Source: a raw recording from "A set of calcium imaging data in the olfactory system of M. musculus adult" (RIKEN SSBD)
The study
In vivo two-photon GCaMP imaging of sensory neurons, their axon terminals in olfactory bulb glomeruli, and mitral/tufted (M/T) cells, comparing activity during nasal airflow and during odors at several dilutions.

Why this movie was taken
It is one trial of a collection pairing periodic with continuous airflow. It shows M/T cells (dendrites in glomeruli, inferred) in a living mouse; GCaMP variant not recorded. Benzaldehyde 1:1000 and periodic airflow (one artificial sniff per 0.6 s) are inferred from file labels and, for airflow, the series' signals. Odor onset at about 48 s, first of six presentations, is inferred from sampled trials; no stimulus or breathing trace exists. Both panels show the same 509 x 24 µm strip (0.66 µm per pixel, enlarged 3x). Top: gray fluorescence, gamma 0.8, lightly smoothed. Bottom: dF/F against the mean of 41-46 s, 4 µm blur: black no change, red +30%, yellow +80%, white +150% or more, blue -25%, cyan -50%. 188 frames, 0.106 s apart, each the mean of 3 scans, cover 41.0-60.8 s of 315 s. Detector offset not subtracted; no motion or bleaching correction, so shifts can mimic signal changes.

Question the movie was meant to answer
Does M/T fluorescence change with the airflow cycle or around the inferred odor time, and if so when, where and in which direction?

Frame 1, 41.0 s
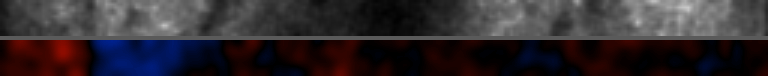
Mitral and tufted (M/T) cells, the output neurons of the olfactory bulb, each send an apical dendrite into one glomerulus, where its tuft receives input from sensory axons sharing one odorant receptor. GCaMP brightens as calcium rises in these dendrites, through synaptic input and spiking, so it reports activity with a lag. In other work, airflow through the nose paces M/T cells even without odor, probably through mechanically sensitive sensory neurons [PMC3027679], while periglomerular and other interneurons can suppress them. Each glomerulus can therefore have its own sign and timing. Here, inferred artificial sniffs every 0.6 s should set a rhythm, and benzaldehyde, expected near 48 s, will test whether odor adds to it, disrupts it or inhibits it.

For now the tissue is in its pre-odor state. Bright mottled neuropil patches tens of micrometres wide, probably dendritic tufts in separate glomeruli, are divided by dimmer gaps. The M/T dendrites are already unequally active: one end patch sits roughly 10% above its baseline mean, while its immediate neighbour sits nearly as far below, with a sharp border between them. Most other territory is near baseline. Adjacent glomeruli may be at opposite phases of the airflow cycle, but one frame cannot separate that from slow spontaneous activity or from a small axial shift of the tissue.

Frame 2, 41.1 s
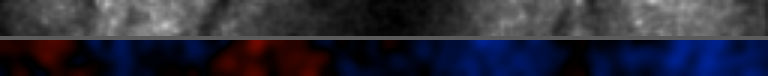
The M/T dendrites redistribute their signal glomerulus by glomerulus within a tenth of a second. The end patch loses much of its roughly 10% excess. Its formerly depressed neighbour recovers most of the way to baseline, and the next patch along rises to about 5% above it. Across the dim gap, the two bright tufted regions in the other half fall together from near baseline to about 8% below.

If these changes are calcium, rises could be M/T cells excited early in an airflow cycle, and falls could be calcium clearing after an earlier burst, perhaps helped by inhibition from periglomerular cells. But GCaMP usually decays over hundreds of milliseconds, so a broad drop in one step could also come from pulse- or breathing-driven movement of the tissue through the focal plane. Slow spontaneous activity now looks less likely. Only recurrence every 0.6 s, in the same glomeruli and order, would tie this to airflow.

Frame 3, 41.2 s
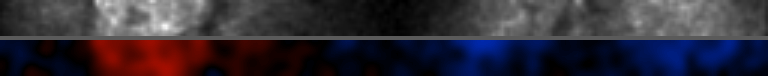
The M/T tuft next to the end patch is now the most active, having climbed from about 8% below baseline through near baseline to roughly 15% above it in two steps. The increase fills that patch and stops sharply at its edges, and its bright spots gain intensity in place. This fits calcium entering the dendrites of one glomerulus through synaptic input and spiking better than sideways tissue movement, though an axial shift is not excluded.

The end patch is already past its high and has sunk to baseline or slightly below, while the dim patch on the other side keeps only about half of its small rise. The tuft and the end patch therefore peak at different moments, perhaps because their sensory input or local inhibition differs in timing. Across the gap, the other two tufted regions remain about 7% below baseline. One sequence does not yet show an airflow rhythm.

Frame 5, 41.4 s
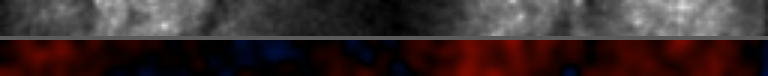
The M/T tufts now swap states. The glomerulus beside the end patch gives up its 15% excess in two steps and returns to baseline. Meanwhile, the two tufted regions across the dim gap climb from about 7% below baseline to roughly 7-9% above it. The outer of these leads slightly in this cycle, and its inner neighbour catches up a step later. The end patch stays low until the last step, then rises again to about 7% above baseline.

The bright spots hold their places while changing intensity, so sideways movement is unlikely. Calcium entry in some glomeruli as others clear it fits airflow-driven input arriving at different phases, perhaps shaped by local inhibition. An axial shift could also brighten some tufts and dim others, and the fall is quick for GCaMP.

The end patch is the first to show high, low, then high again, about 0.4 s apart. Its new rise may not have peaked, so this hints at a rhythm without yet establishing a 0.6 s period.

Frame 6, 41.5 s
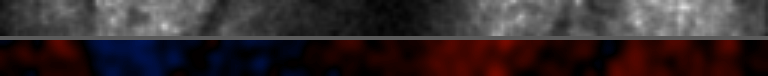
The M/T tuft beside the end patch keeps losing calcium signal, passing from near baseline to about 4% below it, while the end patch stays about as far above and the border between them returns. This begins to recover the arrangement seen at 41.0 s, though more weakly. The tuft has now gone low, high and low in about 0.5 s, making it a second region whose swing could fit a 0.6 s sniff cycle. One near-cycle is still not a rhythm.

The two tufted regions across the dim gap hold most of their 6-9% excess, so the fall is local. Excitatory input may have ended earlier in this glomerulus, letting calcium clear, with periglomerular inhibition possibly deepening the trough. Being below the mean need not require inhibition, because that mean includes its own peaks. The patch's border and inner texture hold, so sideways movement does not explain the fall, though axial movement still could contribute.

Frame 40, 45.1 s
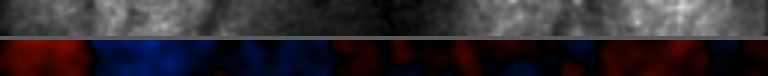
The M/T tufts are still in their pre-odor state, and now there is good evidence of a rhythm. The tuft beside the end patch climbs from about 13% below baseline to roughly 12% above in two steps, then falls back to about 7% below. The regions across the dim gap dip as it recovers and rise after it declines. The end patch stays low during its neighbour's peak and rises last, to about 10% above baseline. This order matches the first cycle about 3.6 s earlier, or six inferred sniffs, with similar amplitudes and no sustained shift, and the tuft has peaked about every 0.6 s in between.

Slow spontaneous activity is now unlikely. Each airflow pulse probably drives sensory input to these glomeruli, with phase set by input timing and local inhibition; the tuft leads the outer region by about 0.1 s. Recurrence does not exclude axial movement locked to breathing or airflow, however, and the tuft's fall remains fast for GCaMP. The rhythm is the background against which odor must be judged.

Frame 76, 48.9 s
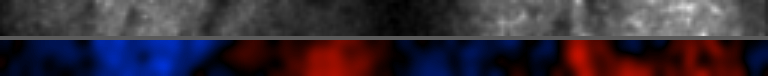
The M/T dendrites show what may be the first odor-driven calcium, about a second after inferred onset and outside the main tufts. In the last step, dim dendrites near the gap rise by about 15 points to 13% above baseline, and a narrow process between the inner and outer tufts jumps to about 17%. Neither had cycled by more than a few percent before. The outer tufts climb too, from about 10% below baseline to 7% above, about 0.3 s before their next airflow peak was due, while their inner neighbour stays slightly below. Benzaldehyde-driven sensory input is the likely cause, because this order and these sites do not belong to the airflow rhythm.

The tuft beside the end patch barely reaches a few percent above baseline at its last turn and then falls for about 0.4 s to roughly 14% below. That does not yet show odor inhibition. Its airflow peaks had already shrunk from about 18% at 45.4 s to 7% or less from 46.1 s, before the inferred odor, and this trough is no deeper than earlier ones. Slow change in airflow drive or focus could weaken it. The end patch, after a peak of about 13%, has sunk slightly below baseline.

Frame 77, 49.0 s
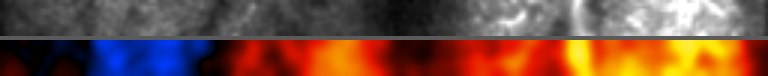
Benzaldehyde now probably drives strong excitation in several glomeruli at once, well beyond the airflow rhythm. Across the dim gap, the outer M/T tufts jump from about 7% to roughly 50-80% above baseline in one step, and their inner neighbour turns from slightly below to about 25-45% above. The narrow process between them reaches nearly 80%, and dendrites in the dim territory on the near side about 40%. Airflow peaks in the tufts were only 5-15%, so odor-evoked sensory input and M/T spiking are the likely source of this calcium.

The tuft beside the end patch sinks to about 17% below baseline with a sharp border, while the end patch returns close to baseline. Opposite signs in separate glomeruli make movement or a global brightness change a poor explanation. Lateral inhibition could hold that tuft down, but so could weaker sensory drive, and its low began as an ordinary airflow trough. Whether it outlasts a full sniff cycle will help decide.

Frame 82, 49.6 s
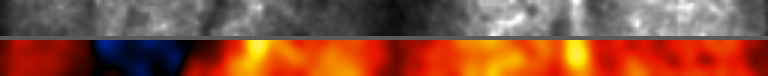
Benzaldehyde's excitation now reaches nearly every glomerulus in view, but as a phased burst rather than a steady rise. The outer M/T tufts across the dim gap peak first at roughly 70-105% above baseline, then drop to about 30%. Their inner neighbour peaks about a step later near 70% and keeps about 50%. The end patch peaks last, at about 50%, before falling to 15-20%. Each airflow pulse therefore probably delivers odor to receptors whose input strength and timing differ, with the end patch still last as it was before odor. The narrow process between inner and outer tufts passes 100% and falls back to about 70%, whereas dendrites just gapward of the end patch's neighbour build from about 30% to 60% and do not drop, so their drive or their calcium clearance is slower.

The tuft beside the end patch stays below baseline throughout, recovering from about 18% to 3% below near the time its airflow peak is due. It has missed one expected peak and reached a lowered one, while its neighbours burst. Odor-evoked inhibition, through periglomerular or other interneurons, could do this. Reduced excitatory input is at least as likely, because in other work suppressed M/T calcium nearly always came with reduced glutamate input to the same glomerulus [PMC8059884].

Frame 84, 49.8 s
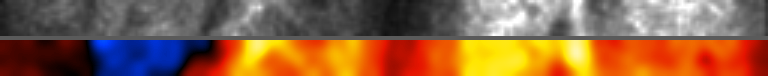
Benzaldehyde-driven calcium builds again in the M/T dendrites across the dim gap before the previous burst has cleared, probably as another odor-laden airflow pulse arrives. The inner tufts climb in two steps from about 50% to 75% above baseline, and the narrow process beside them reaches about 95%, with its brightest part beyond 120%. The outer tufts rise only from about 30% to 43%. The inner glomerulus therefore gains more this time, and it matches its first peak while the outer one falls far short, so the two may adapt differently.

The end patch meanwhile clears from 15-20% to within about 7% of baseline, consistent with its late phase. Its neighbour reverses its recovery, falling from about 3% to 13% below with a sharp border. This tuft still swings, but around a lowered level, which suggests that airflow drive persists beneath odor-evoked inhibition or a cut in odor-free sensory drive. The renewed dip partly reflects its usual opposite phase.

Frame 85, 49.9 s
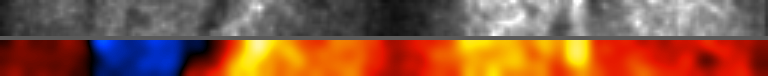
The second odor-laden burst has already passed its peak across the dim gap. The inner M/T tufts slip from about 75% to 63% above baseline, the narrow process beside them from 95% to 80%, and the outer tufts from about 43% to 30%. On the near side the response divides: dendrites nearest the gap slip to just over 50%, while those next to the end patch's neighbour keep climbing, from about 65% to 73%, as expected if their input is later or those cells keep firing. The outer tufts peaked at only about half their first burst, so sensory adaptation or growing inhibition may already be limiting them; two bursts cannot separate these.

The end patch brightens fairly evenly, from about 7% to 14% above baseline, as the others decline, so its late phase survives the odor. Its neighbour stays about 13% below with the same sharp border, now more than a second after it went low. That favors a response to odor over an ordinary airflow trough, but inhibition and reduced sensory input would look the same.

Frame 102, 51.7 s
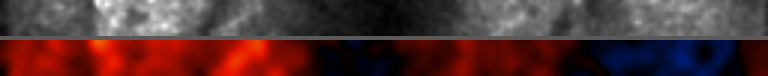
The glomeruli swap signs, and the switch takes barely one airflow cycle. The M/T tuft beside the end patch leaves its low abruptly, going from about 12% below baseline at 50.0 s to nearly 30% above at 50.2 s, just when its next airflow peak was due. It then cycles from near baseline up to 38% at 50.8 s and settles at 20-30%, higher than its pre-odor peaks. The outer tufts, which led the odor burst, reach baseline by 50.3 s and then stay about 3-14% below it. Their inner neighbour declines to 10-20% excess, and the narrow process returns to baseline by about 50.8 s.

The once-suppressed tuft may rebound as inhibition lifts or receive delayed sensory input; its rise on one sniff fits either. In the outer tufts, receptor adaptation or delayed inhibition could remove airflow drive. Odor duration is unrecorded, so this could be late response or after-effect. The tuft's dark interior gap keeps its place, arguing against sideways movement.

The dendrites just gapward of this tuft keep bursting on the 0.6 s rhythm, to about 97% at 50.7 s and 80% at 51.3 s, before falling below 30% by 51.7 s. They and the tuft beside them therefore now rise together, although their onsets differed by about a second.

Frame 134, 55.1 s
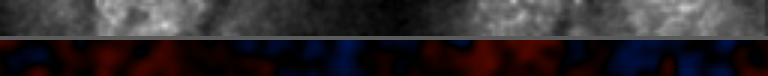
The M/T dendrites return gradually toward their pre-odor state, so benzaldehyde's excitation and the sign swap that followed were transient. The tuft beside the end patch keeps its excess for about three more seconds, with airflow peaks shrinking from about 32% at 52.0 s to 16% at 54.4 s, and only near 54.7 s swings clearly below baseline again. By 55.1 s it moves within about 7% of it. The dendrites on its gap side give smaller late bursts, about 40% at 51.9 s and 20% at 53.2 s, then stay near baseline, indicating that odor-evoked calcium has cleared.

The inner tufts overshoot the other way: from about 52.3 to 55.0 s they stay below baseline and their airflow peaks barely reach it, until they turn from about 7% below to 6% above at the end. The outer tufts still cycle, from about 5% above to 10% or more below. Airflow input therefore probably outlasts the odor response and paces these glomeruli again as inhibition and receptor adaptation wear off at different rates. Lateness in the outer tufts at the final turn is within ordinary variability.

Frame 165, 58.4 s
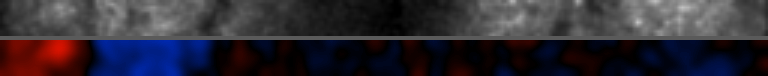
The M/T dendrites again run an airflow cycle in the pre-odor order, so recovery from benzaldehyde looks largely complete, but the spacing differs. The tuft beside the end patch rises from about 12% below baseline to 11% above in two steps, then sinks back to about 12% below, a larger swing than at 55.1 s. Both tufted regions across the dim gap peak next, near 10%, and the end patch comes last at about 19%. The tuft now leads the outer region by almost 0.2 s, against about 0.12 s before odor, and its earlier cycles in this interval are weak, peaking at 7% or less.

The end patch also rode above baseline for about a second, peaking at 19% at 56.5 s and 23% at 57.2 s, before dropping to baseline at 58.0 s; this may be spontaneous or delayed input. Airflow probably still drives each glomerulus at its own delay, and slowly recovering receptors or inhibition could lengthen some delays. The tufts average a few percent below their baseline mean, but so did several in the last two seconds before odor, so that deficit need not be an odor effect. The tuft's interior gap stays in place, which argues against sideways movement; axial movement could still add to the fast swings.

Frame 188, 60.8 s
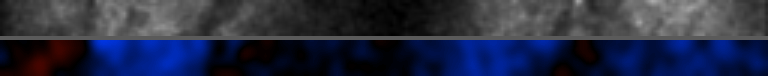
The M/T dendrites remain in the airflow rhythm 12-13 s after inferred odor onset, with a weaker last cycle in most tufts. The tuft beside the end patch climbs from slightly below baseline to only about 6% above, after reaching 17% at 59.2 s, then sinks to about 14% below. The outer tufts recover from about 16% below to just 2% above, and the end patch again comes last, holding 11-14% for two steps as its neighbour falls. The inner tufts reach only baseline before dropping about 11% below, although they had peaked at 12-13% in the two strong cycles just before.

Glomerular order therefore survives, while drive to some tufts is probably lower in this one cycle. Because the inner tufts were at full strength 0.6 s earlier, ordinary cycle-to-cycle variability explains this better than lingering inhibition, though bleaching or slow axial drift could add to it. Taken together, airflow sets a modest, glomerulus-specific rhythm; benzaldehyde probably overlaid it with brief excitation in most glomeruli, early suppression and later rise in one, and sign changes that largely faded.

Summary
M/T dendrites collect sensory input within separate, inferred glomeruli, and GCaMP reports their calcium with a lag. Before odor, several tufts cycled about 5-15% either side of baseline every 0.6 s in a repeated order: the tuft beside the end patch, then the tufts across the gap about 0.12 s later, then the end patch. Airflow-driven input with glomerulus-specific delays probably sets this rhythm.

At 48.9 s a narrow process and dim gap-side dendrites brightened out of rhythm, and by 49.0-49.4 s the tufts across the gap had risen to about 70-90% and the end patch to about 50%, while the tuft beside the end patch fell to about 18% below baseline. That tuft stayed below baseline until 50.1 s, then switched within 0.2 s to nearly 30% above as the outer tufts sank below. Dendrites on its gap side burst at 0.6 s intervals until about 51.4 s. The tuft's excess faded by about 54.7 s, and airflow cycling continued to 60.8 s. Odor-driven input, changes in glutamate drive, local inhibition and receptor adaptation could all shape this sequence.

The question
Yes for airflow, and probably yes for odor. The tufts cycle at 0.60 s, by about 8-10% in the three largest, each at its own phase. In a companion trial of the same field labelled continuous airflow, the 0.6 s component nearly vanishes (about 1-2%), so the rhythm depends on pulsed airflow rather than on heartbeat or the mouse's own breathing. Excitation begins about a second after inferred odor onset (48.9-49.0 s) in the tufts across the gap and gap-side dendrites, then the end patch; the tuft beside it first falls, then rises from 50.2 s. The companion trial repeats this excitation, early dip and late rise, so they do not need airflow pulses. Sideways movement stayed within about 0.4 µm and had no 0.6 s component. Axial movement locked to the airflow could still add to the small cycles. Benzaldehyde as the cause remains inferred without a stimulus trace, and this tuft's airflow peaks had already shrunk from 46.1 s, before the odor.

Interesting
1. One tuft switched from about 12% below baseline to nearly 30% above within 0.2 s, on a single sniff. This could be release from inhibition, rebound firing or late sensory input. In other work suppressed M/T calcium nearly always accompanied reduced glutamate input [PMC8059884], so direct inhibition should not be assumed. The reversal is fairly certain, its cause is not. Check all six presentations, then image glutamate on M/T dendrites alongside their calcium while blocking GABA receptors locally.

2. Dendrites beside that tuft stayed excited for over 2 s, with bursts 0.6 s apart, then fell after 51.4 s. The outer tufts' second burst was already only half their first, while the inner tufts' was undiminished. Sustained and adapting glomeruli may carry different information. The fall could mark odor offset, but with continuous airflow the same dendrites faded gradually from about 50.4 s, so the offset is a guess. Record odor with a photoionization detector and vary its duration.

3. The airflow order returned after odor, but delays looked longer: the tuft's lead over the outer region went from about 0.12 to 0.17 s, and the end patch's lag behind it from about 0.05 to 0.12 s. Adapted receptors or altered inhibition might slow some inputs. I am moderately sure of the first, less of the second, and one presentation cannot tie either to odor. Average cycles against a recorded airflow trace, vary the sniff rate, and use a calcium-insensitive fluorophore to control for movement.

